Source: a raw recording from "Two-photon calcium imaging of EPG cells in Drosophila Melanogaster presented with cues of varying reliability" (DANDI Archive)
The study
The authors image EPG (head-direction) neurons in head-fixed Drosophila walking on an air-supported ball, and ask how cue reliability shapes the head-direction signal and how cues are combined and learned. Cues are a bright stripe on a 360-degree LED panorama and/or wind.

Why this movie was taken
It is one of many recordings across flies and cue conditions. Here fly 35, an adult female (60D05/GCaMP7f), has stripe and wind together, both in closed loop (moving with her turns). EPG axons are in the protocerebral bridge, which runs across the frame; each half maps the full circle. GCaMP7f brightens with calcium. Top: fluorescence, mean of 12 planes. Bottom: rise above each pixel's 20th percentile in the clip, more smoothed; leftover brain movement also shows. 183 frames, 0 to 59.49 s, about 0.33 s apart, 3 volumes averaged per frame; in-plane motion corrected (up to 6.9 raw px). Scale not recorded; view rotated, possibly mirrored. Cumulative heading: 0 at 0 s, -160 at 7.5 s, -347 at 16.5 s, -163 at 19.5 s, about -185 from 24 to 31.5 s, -251 at 36 s, -314 at 58.5 s. The excerpt had the most turning of three random stretches.

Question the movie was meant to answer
Where in the bridge is EPG activity, and how, if at all, do its position and brightness relate to the fly's turning?

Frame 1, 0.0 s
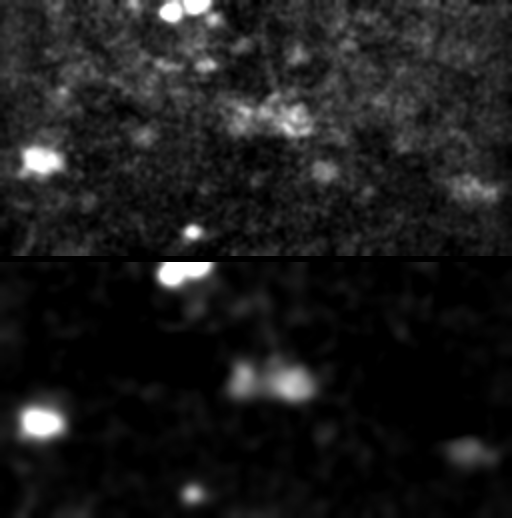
The EPG neurons hold the fly's sense of heading as a localised bump of activity. Each has dendrites in one wedge of the ellipsoid body ring and an axon in one bridge glomerulus. Work in other flies shows that local excitation and broad inhibition sustain one bump, while turn-driven inputs push it around the ring and visual and wind inputs, via ring neurons, anchor it. Because each half of the bridge maps the full circle, one heading should appear as two matching peaks that move the same way along the bridge and reappear at the opposite end of their half. With stripe and wind both following her turns, the test is whether the peaks track her rotation and whether their strength changes with it.

At heading 0, GCaMP7f reports raised calcium at both outer ends of the bridge and in two patches flanking the middle, with the long arms between them quiet. That fits a single bump straddling the seam of the map, so each half is active at both its ends. One outer end is about twice as bright as the other, and its seam partner, across the midline in the other half, is the stronger midline patch. The bump therefore probably peaks slightly to that side of the seam, though unequal labelling or depth could contribute. Compact bright spots off the bridge are probably EPG cell bodies or neurites. One frame cannot show tracking.

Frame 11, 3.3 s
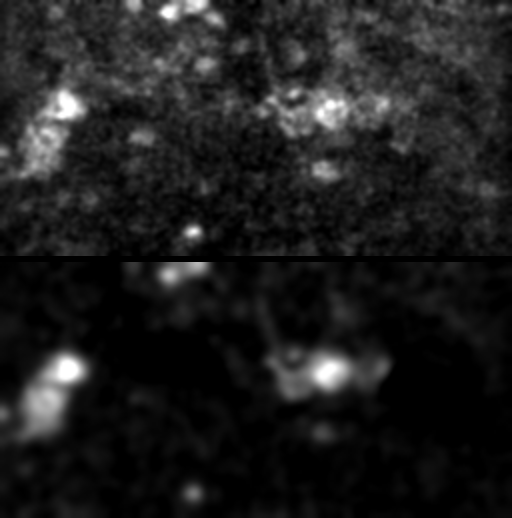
The heading bump leaves the seam and moves the same way along both halves of the bridge. In one half, EPG activity passes from the outer end into the adjoining glomeruli toward the midline; in the other, it passes from beside the midline outward. The seam partners, the second midline patch and the far outer end, fade by about 1.6 s. This matched shift supports a single bump read out twice. It is uneven: a first step at 1.0-1.6 s, a partial return by 2.6 s, then a larger advance by 3.3 s.

She is turning in the negative direction, reaching -79 degrees at 1.5 s and -109 at 3.0 s, so turn-driven PEN input is probably pushing the bump. The bump falls well behind her: by 3.0 s it has moved only about one glomerulus, roughly 35-40 degrees. Its partial return has no counterpart in the sampled headings, although a brief counter-turn between samples could be missed. The dimmer trailing patch could be persisting activity or slow GCaMP decay. The bright off-bridge spots dim steadily, which suits cell bodies of EPGs tuned to the starting heading.

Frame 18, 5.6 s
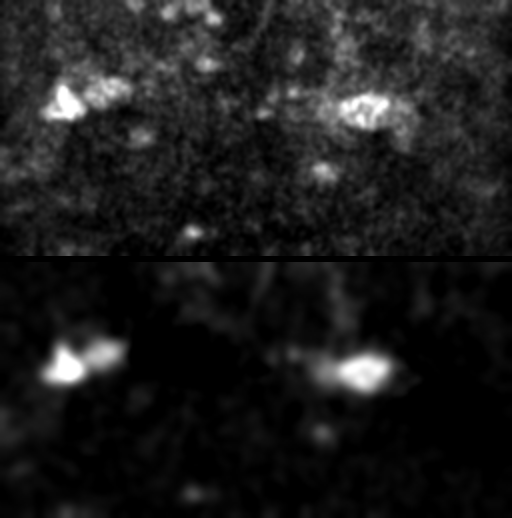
The EPG bump pauses, then steps onward in the same direction in both halves of the bridge. From 3.6 to 4.9 s its leading glomeruli hold their place while the trailing ones slowly dim. By 5.2 s the next glomerulus toward the midline switches on in one half, and activity shifts outward in the other. By 5.6 s the newly recruited regions are stronger and the oldest trailing ones nearly dark. The near-simultaneous step strengthens the single-bump reading.

Her turning is slowing here, from -109 at 3.0 s to -137 at 4.5 s and -155 at 6.0 s, so the step need not mark a burst. It narrows the bump's lag, which suggests that the network is catching up with earlier turning; PEN drive or a pull from stripe and wind could each do this. One half keeps its peak in the old glomerulus while the other hands its peak on. In other flies the two halves are offset by 22.5 degrees because neighbouring ring wedges project to opposite sides [PMC9477501], so they need not hand over together. Activity in the half that hands over brightens with the step, but one step cannot establish a link to movement.

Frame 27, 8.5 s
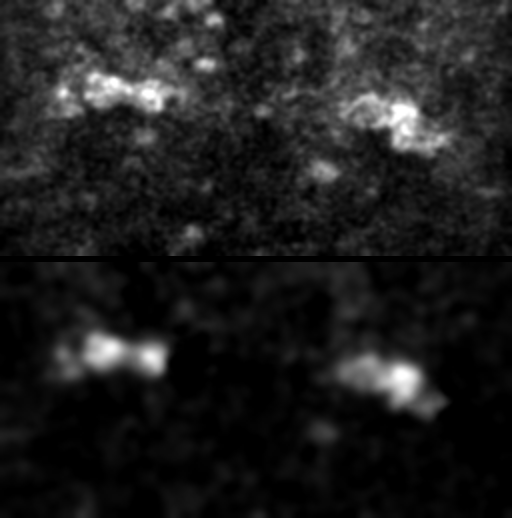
The EPG bump holds its position for about two seconds, then jumps onward in the same direction in both halves of the bridge. Until 7.8 s the same glomeruli stay active, with only slight wavering at the edges. By 8.5 s one half has passed its peak toward the midline, leaving the old glomerulus dim, and the other has passed its peak outward. The half that lagged at 5.6 s now shifts too, so its mismatch was temporary.

The hold falls where she is nearly still, at -155 at 6.0 s and -160 at 7.5 s, so recurrent excitation is probably sustaining the bump. The jump falls within her 95-degree turn to -255 by 9.0 s, the right time and direction for PEN drive. The held bump lies short of the middle of each arm, only about 90-110 degrees from its start, so it still trails her heading by some 50-70 degrees. Activity now spans about three glomeruli per half, perhaps smeared by averaging during motion. The bump stayed bright while she barely turned, and its peaks do not clearly brighten with the jump, so here strength does not rise with movement.

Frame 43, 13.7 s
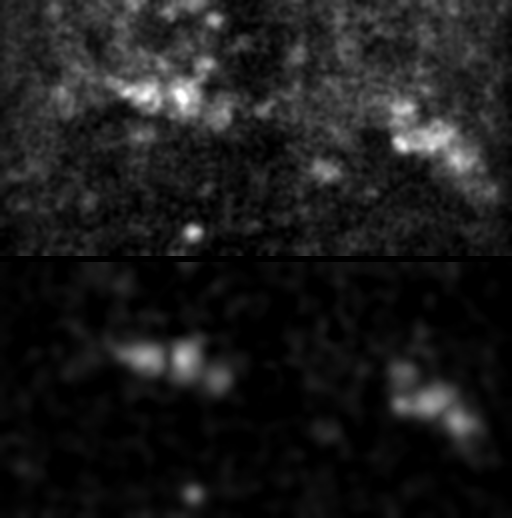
The EPG bump stays near one place for about four seconds, apart from one brief excursion, then jumps onward in the same direction in both halves of the bridge. Around 10.1-11.1 s its leading edge reaches one to two glomeruli further along both halves while the trailing glomeruli dim; by 11.4 s this has been undone. Her heading does the same, from -255 at 9.0 s to -266 at 10.5 s and back to -246 at 12.0 s, so the bump is following even a small turn and return.

By 13.4-13.7 s activity has passed into glomeruli nearer the midline in one half and nearer the outer end in the other, approaching the seam where the bump began. This matches her turn to -305 by 13.5 s, probably relayed by PEN neurons, although the bump remains well behind her.

The bump weakens late in the hold, then is dimmer and spread over about three glomeruli after the jump. Averaging across a fast shift, slow GCaMP kinetics and a change of glomeruli could all contribute, so this step does not show movement brightening it. An off-bridge spot lights up at 10.5-10.8 s, together with the brief excursion, so it may belong to a cell tuned further along the map.

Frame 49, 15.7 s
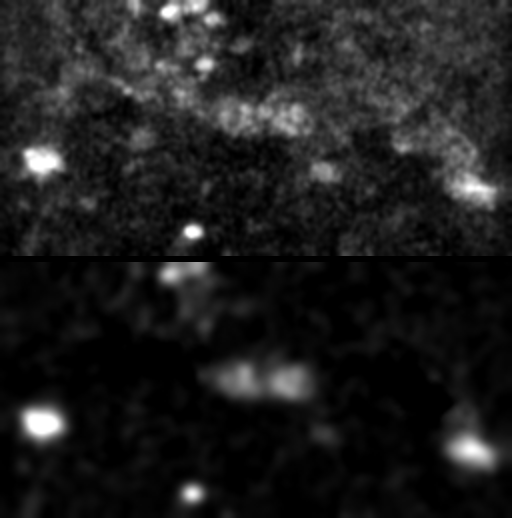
The EPG bump completes its circuit of the map and arrives back at the seam. From 14.1 to 15.0 s it mostly holds, shedding its trailing glomeruli and strengthening slightly on its leading side. Between 15.0 and 15.7 s it jumps: the first half's peak moves to the midline while its outer end lights up, and the other half concentrates at its outer end while its own midline patch appears. By 15.7 s the arms are nearly quiet and the four-patch pattern of heading 0 is back.

This wraparound strongly supports one circular bump read twice. It also fits her rotation, since -347 at 16.5 s is only 13 degrees short of a full turn. The jump is more than the turn that accompanies it: she rotates only from -323 at 15.0 s to -347, while the bump travels about 90 degrees. It had trailed her through most of the circuit and now catches up, so PEN drive is probably joined by a pull from the stripe or wind, though nothing here separates them.

The outer end that was brightest at the start is the brightest again, so brightness depends partly on which glomeruli are active, confounding any link to turning. Off-bridge spots brighten with the return, consistent with cell bodies tuned to this heading.

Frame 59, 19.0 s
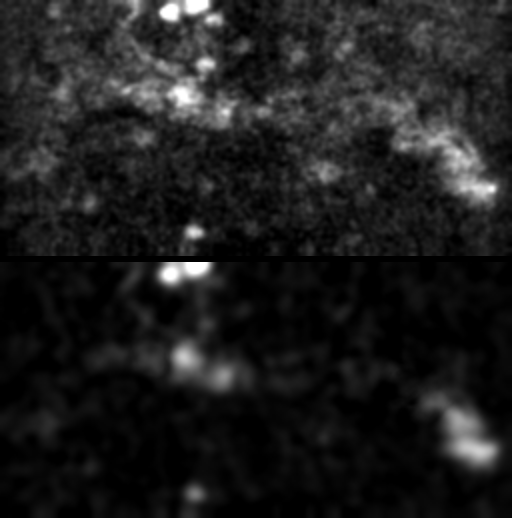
The EPG bump rests at the seam for about a second, then reverses. The four-patch pattern persists to 16.7 s. By 17.0-17.3 s one half has lost most of its outer-end calcium and its midline activity has begun moving outward, while the other loses its midline patch and activity spreads inward from its outer end. Both shifts run opposite to the earlier circuit, fitting her switch to positive turning, from -347 at 16.5 s to -304 at 18.0 s. PEN neurons favouring the opposite direction probably now dominate.

The size fits too. The bump has moved about one glomerulus, roughly 50-60 degrees, by 18.0 s, against her 43, so it no longer lags as it did on the outward circuit. The peaks barely move from 18.0 to 18.6 s, and at 19.0 s weak activity reaches farther along both arms, perhaps the first sign of the larger turn that brings her to -163 by 19.5 s.

The moving bump is not clearly brighter. An off-bridge spot dims with the seam activity, whereas a pair above the bridge stays bright, suggesting different tuning or slow calcium decay.

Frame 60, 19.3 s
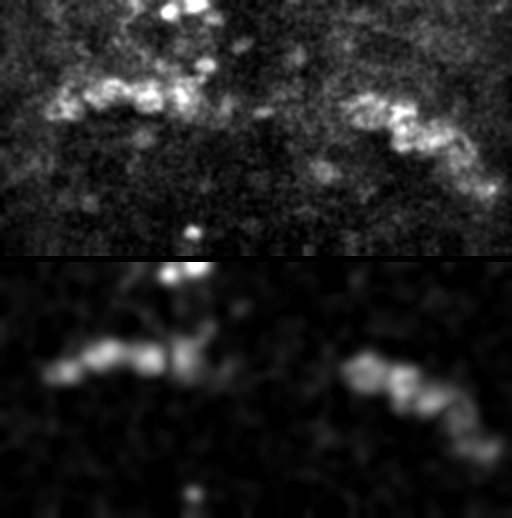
The EPG bump sweeps away from the seam within a single frame, one of the fastest shifts so far. In one half, activity spreads from beside the midline to about four glomeruli reaching the outer arm, while the midline patch nearly goes dark. In the other, it leaves the outer end and fills the arm toward the midline. Both fronts move against the earlier circuit, consistent with positive turning that takes her from -304 at 18.0 s to -163 by 19.5 s. Most of the expected shift is now made up, so the bump follows this fast turn closely.

PEN neurons probably drove this. The four- to five-glomerulus spread in each half need not be a wider bump: three volumes are averaged while it moves, and GCaMP7f decays slowly in the cells it leaves, which still glow dimly at the outer end.

Total EPG calcium rises by about 40% in this one frame because more glomeruli are lit, but the brightest peaks are not clearly stronger. The fast turn therefore coincides with more activity overall, part of which could be calcium left in vacated cells.

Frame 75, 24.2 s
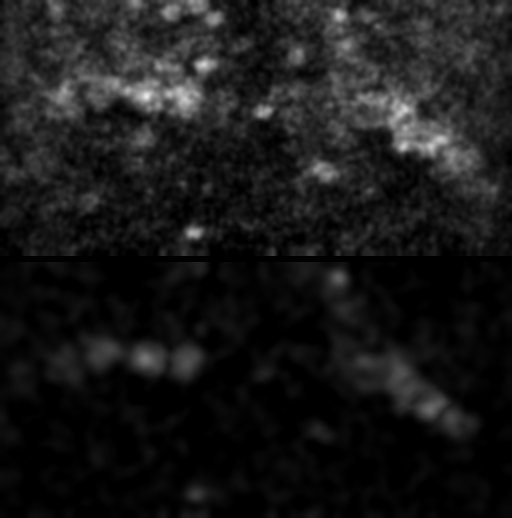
The EPG bump settles near the middle of each arm, then dims and slips further as the fly stops turning. The seam-side glomeruli fall silent by 20.3 s, narrowing the smear of the fast sweep. At 19.5-21 s the bump lies about 160-180 degrees from its start, in step with her heading of -163, whereas at the same heading on the outward turn, at 7.5 s, it was more than one glomerulus behind. The outward mismatch was therefore lag rather than a fixed distortion of the map.

After dimming in place, the bump brightens at 22.2-22.9 s and steps briefly in the positive-turn direction in both halves. Her sampled headings change only from -162 to -177, so this is an unsampled turn or internal drift. By 24.2 s it has slid back by about one glomerulus, toward the midline in one half and outward in the other, although she turns only from -177 to -185.

The peaks fall to about half their 20 s level as her turning stops, suggesting that turn or locomotor drive helps keep the bump strong. Some off-bridge spots stay bright, so focus loss alone is unlikely. The pair above the bridge fades over seconds, favouring slow calcium decay in seam-tuned cells.

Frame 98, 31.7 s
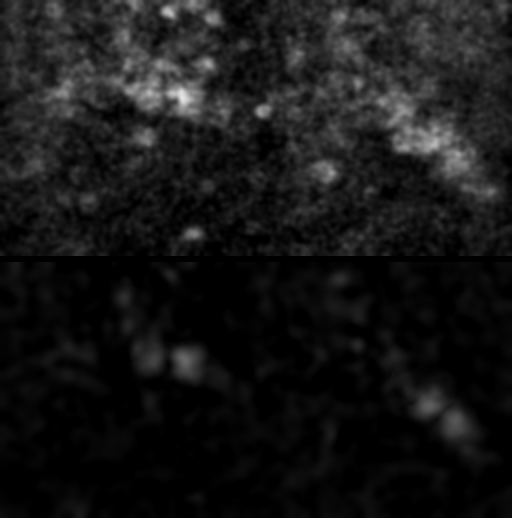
The EPG network keeps a bump while the fly's heading stays fixed at -185 to -186, but the bump is weak and has slipped away from her heading. By 24.5-25 s it has moved on to two adjoining glomeruli nearer the midline in one half and nearer the outer end in the other. These dominate for the rest of the stretch, about 220-240 degrees from the start, roughly one glomerulus beyond her heading. She was not turning, so this is internal drift or a pull from the cues, not PEN-relayed rotation. Recurrent excitation probably sustains the core while inhibition clears the trailing flank, where residual calcium also decays.

Within each pair, activity tips briefly in the negative-turn direction at 28.1 and 29.1 s, each time for a single frame. Both halves tip together while off-bridge spots keep their places, so this is probably a small internal wobble.

The peaks stay at less than half their strength after the 19 s turn, while some off-bridge spots barely change. In other flies EPG bump amplitude rises with turning speed, and blocking PEN output weakens the bump [PMC5440168], so lost turning or walking drive is a likely cause. Glomerulus identity or arousal could also contribute.

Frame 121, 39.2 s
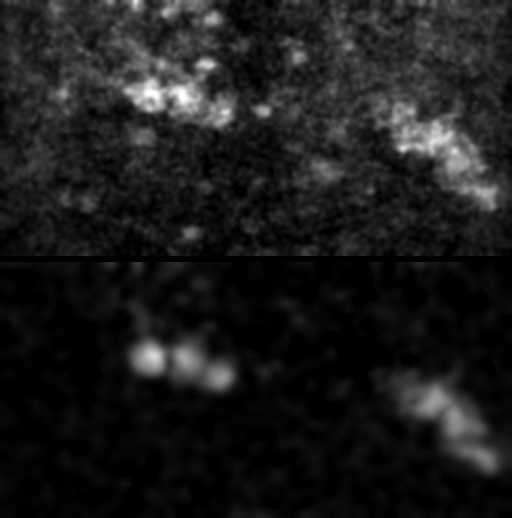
The EPG network leaves its weak, steady state: from 32.7 s the bump strengthens, roughly doubling by 33.3 s, and shifts in the positive-turn direction, outward in one half and toward the midline in the other. She has turned only from -186 to -193, yet the bump moves back about one glomerulus, which restores its match to her heading. Cues or self-motion input have probably corrected the drift of the still period. It advances in the negative direction by 34.0-34.3 s, slips back at 34.6 s, then moves on more gradually as she turns to -235 at 34.5 s and -251 at 36.0 s.

From 36.0 to 37.5 s she stops at -251. The bump dims by about a third and slides roughly another 40 degrees in the negative direction, ending close to her heading. It trailed her at 36 s, so this slide may be the network settling onto the cues. As she resumes small turns, to -260 at 39.0 s, the bump brightens again; by 39.2 s it spans about three glomeruli per half, with one half's strongest peak tipped back.

The bump therefore strengthens when turning resumes and weakens when it stops. Glomeruli already active at 31.7 s take part, so identity alone cannot explain the gain. Walking or arousal could accompany the turning.

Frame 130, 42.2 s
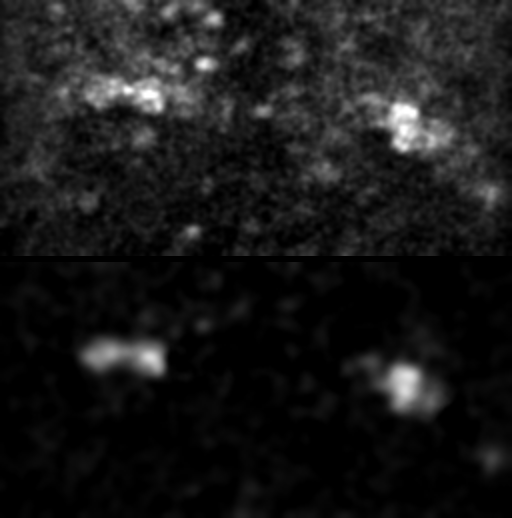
The EPG bump holds, then jumps back along the map in the positive-turn direction. Until 40.5 s the same three glomeruli stay active in each half, with only a flicker at the trailing one. By 41.2 s activity has moved outward in one half and toward the midline in the other, by roughly one to one and a half glomeruli, or 45-70 degrees, and it stays there through 42.2 s.

She turns the same way, from -263 at 40.5 s to -237 at 42.0 s, so PEN drive probably triggers the jump. The bump overshoots, moving about twice as far as she turns and ending some 45-70 degrees from her heading, so a brief larger turn between samples or an internal jump is also possible.

The bump tightens to about two glomeruli per half and brightens, especially in the half moving toward the midline. It stays bright for about a second after stopping, so its strength outlasts the movement itself. Most vacated glomeruli dim within 0.7 s, leaving faint activity at one outer end; GCaMP decay alone therefore explains the earlier seconds-long fading less well.

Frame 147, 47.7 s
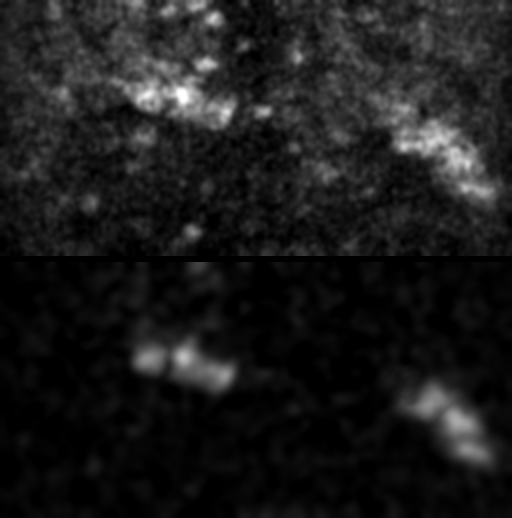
The EPG bump gives up its 41.2 s positive-direction excursion and slides the negative way, toward the midline in one half and outward in the other, while the fly hardly turns. At 43.1 s it still holds and even leans slightly positive. By 44.1 s the old peaks have collapsed and weak activity spans about three glomeruli per half, then gathers further along by 45.1-45.8 s. This is a shift of about one glomerulus, some 50 degrees, yet her heading changes only from -236 at 43.5 s to -240 at 45.0 s.

PEN-relayed rotation therefore cannot account for the slide. It brings the bump back into line with her heading, so anchoring by the stripe and wind is a plausible cause; internal drift is another.

The bump falls to about half its strength as she stops turning and stays weak until 46.4 s, too long for motion averaging alone, while off-bridge spots remain visible. This is the same pairing of stillness, dimming and negative drift seen from 24 s. After a small slip back at 46.7 s it brightens abruptly at 47.1 s, and by 47.7 s recruits the leading glomeruli toward the seam. She turns only from -243 to -248 between 46.5 and 48.0 s, so this recovery may reflect walking, arousal or small unsampled turns.

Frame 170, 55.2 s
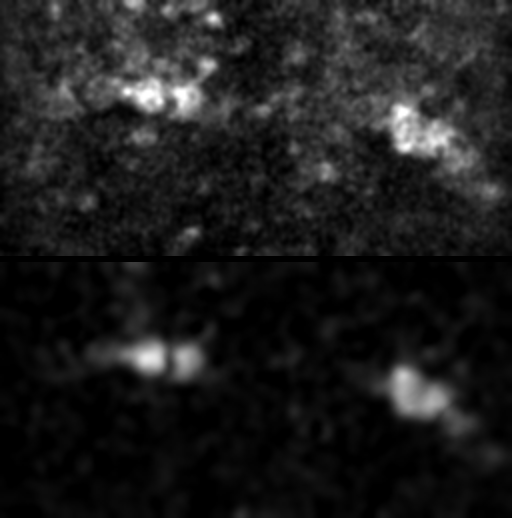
The EPG bump swings back and forth by about one glomerulus as the fly makes alternating turns. It leans in the positive direction at 48.4-49.0 s, advances toward the seam at 49.4-50.3 s, returns at 51.0-51.3 s, advances again at 52.0-52.6 s, then takes a positive-direction position that it largely holds from 53.6 to 55.2 s. Both halves always move the same way. The 47.7 s advance was therefore one swing, not a lasting shift.

Her heading does the same: -248 at 48.0 s, -309 at 49.5 s, -262 at 51.0 s, -301 at 52.5 s and -287 at 54.0 s. The bump reaches each extreme at or shortly after hers, so turns relayed by opposing PEN populations are the likely cause and internal wobble is not needed. Off-bridge spots keep their places, so brain movement is an unlikely cause.

The bump's position stays some 40-75 degrees short of her heading at most of these samples, so it follows the changes better than the absolute angle.

It remains bright throughout this turning, about twice as strong as in the still stretch before 47 s. By 55.2 s two glomeruli per half dominate, slightly brighter than at 52.6 s.

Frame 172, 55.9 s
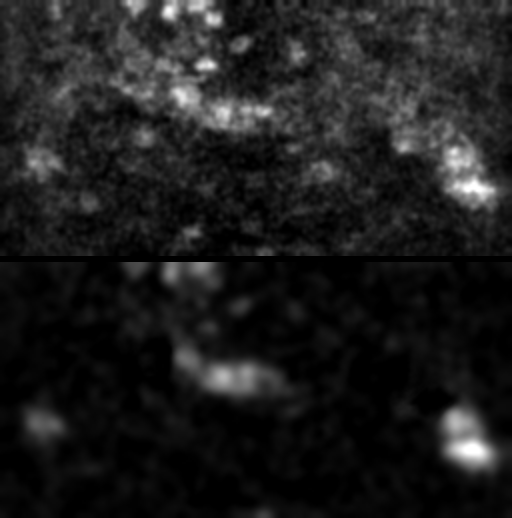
The EPG bump makes a fast jump in the negative-turn direction, travelling about two glomeruli toward the seam in under 0.7 s. In one half it moves toward the midline, and in the other it moves to the outer end. At 55.6 s the old and new glomeruli glow together, dimly, as expected if a fast shift is averaged. By 55.9 s most vacated glomeruli are nearly dark, and the first half's own outer end has lit up, so its activity is wrapping around the map.

The jump follows a negative turn that takes her from -287 at 54.0 s to -335 at 55.5 s, only 25 degrees short of a full turn. The bump now sits close to where that heading predicts, so PEN input is the likely driver. It stayed in its old position until 55.2 s, so either most of the turn came late in that interval or the network again moved in a step and caught up.

Spots above the bridge brighten with the arrival, supporting seam-tuned cell bodies. The two halves differ in brightness: one outer end becomes intense while the other half's peak is weaker than before, so glomerulus identity still confounds frame-by-frame links to turning.

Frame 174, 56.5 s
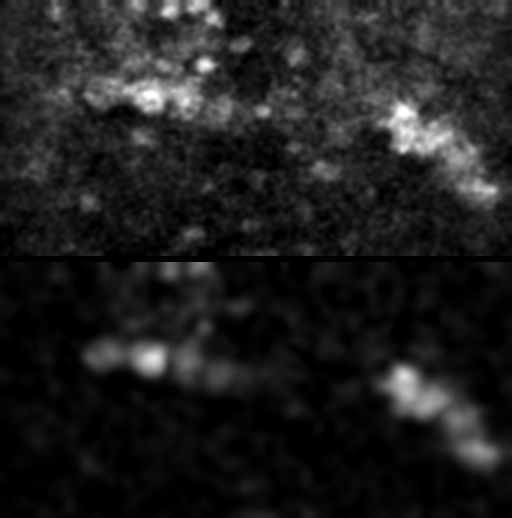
The EPG bump reverses within half a second and sweeps back from the seam in the positive-turn direction. It starts gently: by 56.2 s the first half's peak has moved slightly outward and its own outer end has faded, while the other half still peaks at its outer end. By 56.5 s both halves have swept on, outward in one and toward the midline in the other, for a total of about two to three glomeruli, or roughly 90-135 degrees.

The fly makes a fast positive turn here, from -335 at 55.5 s to -256 at 57.0 s, so PEN drive is the likely cause. The bump moves somewhat farther than she does, as it did in the positive step at 41.2 s. Each half now lights about four glomeruli, as in the 19.3 s sweep, so averaging and lingering calcium in the vacated cells probably widen the bump.

The first half's peak brightens while the other's falls below its earlier outer-end intensity, so the two halves do not gain strength together. The 55.9 s visit to the seam was brief because her turn was, too.

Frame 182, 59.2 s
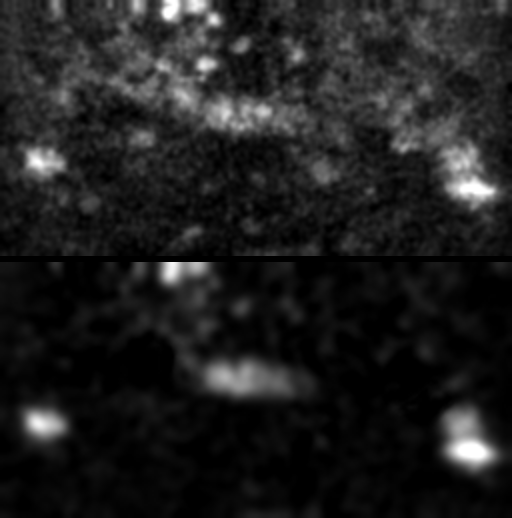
The EPG bump steadies after its backward sweep, then returns to the seam in the negative-turn direction. By 56.9 s it has tightened to about two bright glomeruli per half as the vacated cells dim, so the width at 56.5 s was mostly averaging and lingering calcium. From 57.5 to 58.8 s it steps gradually toward the midline in one half and outward in the other. By 59.2 s it jumps: both outer ends blaze, midline activity spreads, and the mid-arms fall quiet.

She turns from -256 at 57.0 s to -314 at 58.5 s, which probably drives these steps through PEN input. At 58.5 s the bump is still more than two glomeruli short of the seam, some 65-80 degrees behind her heading. The 59.2 s jump removes that lag: the bump then lies about one glomerulus short of the seam, where -314 places it. The network again follows a turn late and in a step, although no later heading is given to exclude a further turn.

The bump dims during the slow steps, and the outer ends brighten at the seam while the midline stays modest, so brightness also depends on which glomeruli are active. Spots above the bridge brighten again, supporting seam tuning.

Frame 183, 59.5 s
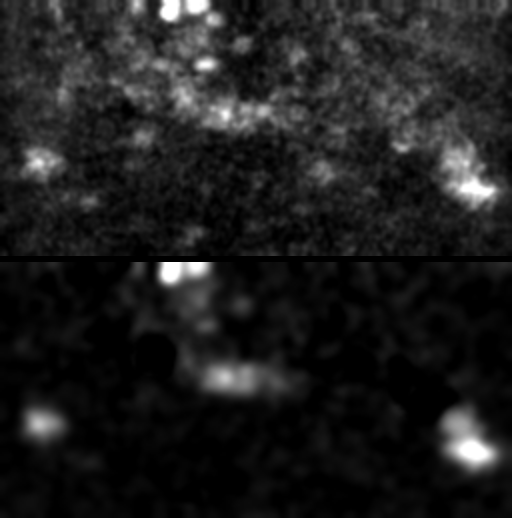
The EPG bump stops near the seam, and the recording ends with all four patches of the starting pattern still present. The two outer ends and the midline glomeruli stay active in the same places while the mid-arms remain quiet, so the 59.2 s jump lasted at least one more frame. The balance is the reverse of the first frame, with the opposite pair of seam patches stronger, so the bump has stopped just short of a full turn, consistent with -314 at 58.5 s. One half's outer end and the other half's midline patch dim slightly together. As seam partners, they would both weaken if the bump leaned back in the positive-turn direction, but one small change cannot separate this from flicker.

The paired spots above the bridge brighten further although the bump has stopped. That fits cell bodies tuned to the seam, where calcium probably builds up and clears more slowly than in the axons.

Overall, the bump's shifts follow the direction of her larger turns, often late and in steps, and it drifts when she is still. Its brightness tends to be high while she is turning and low while she is still, with some exceptions and with differences between glomeruli adding to it.

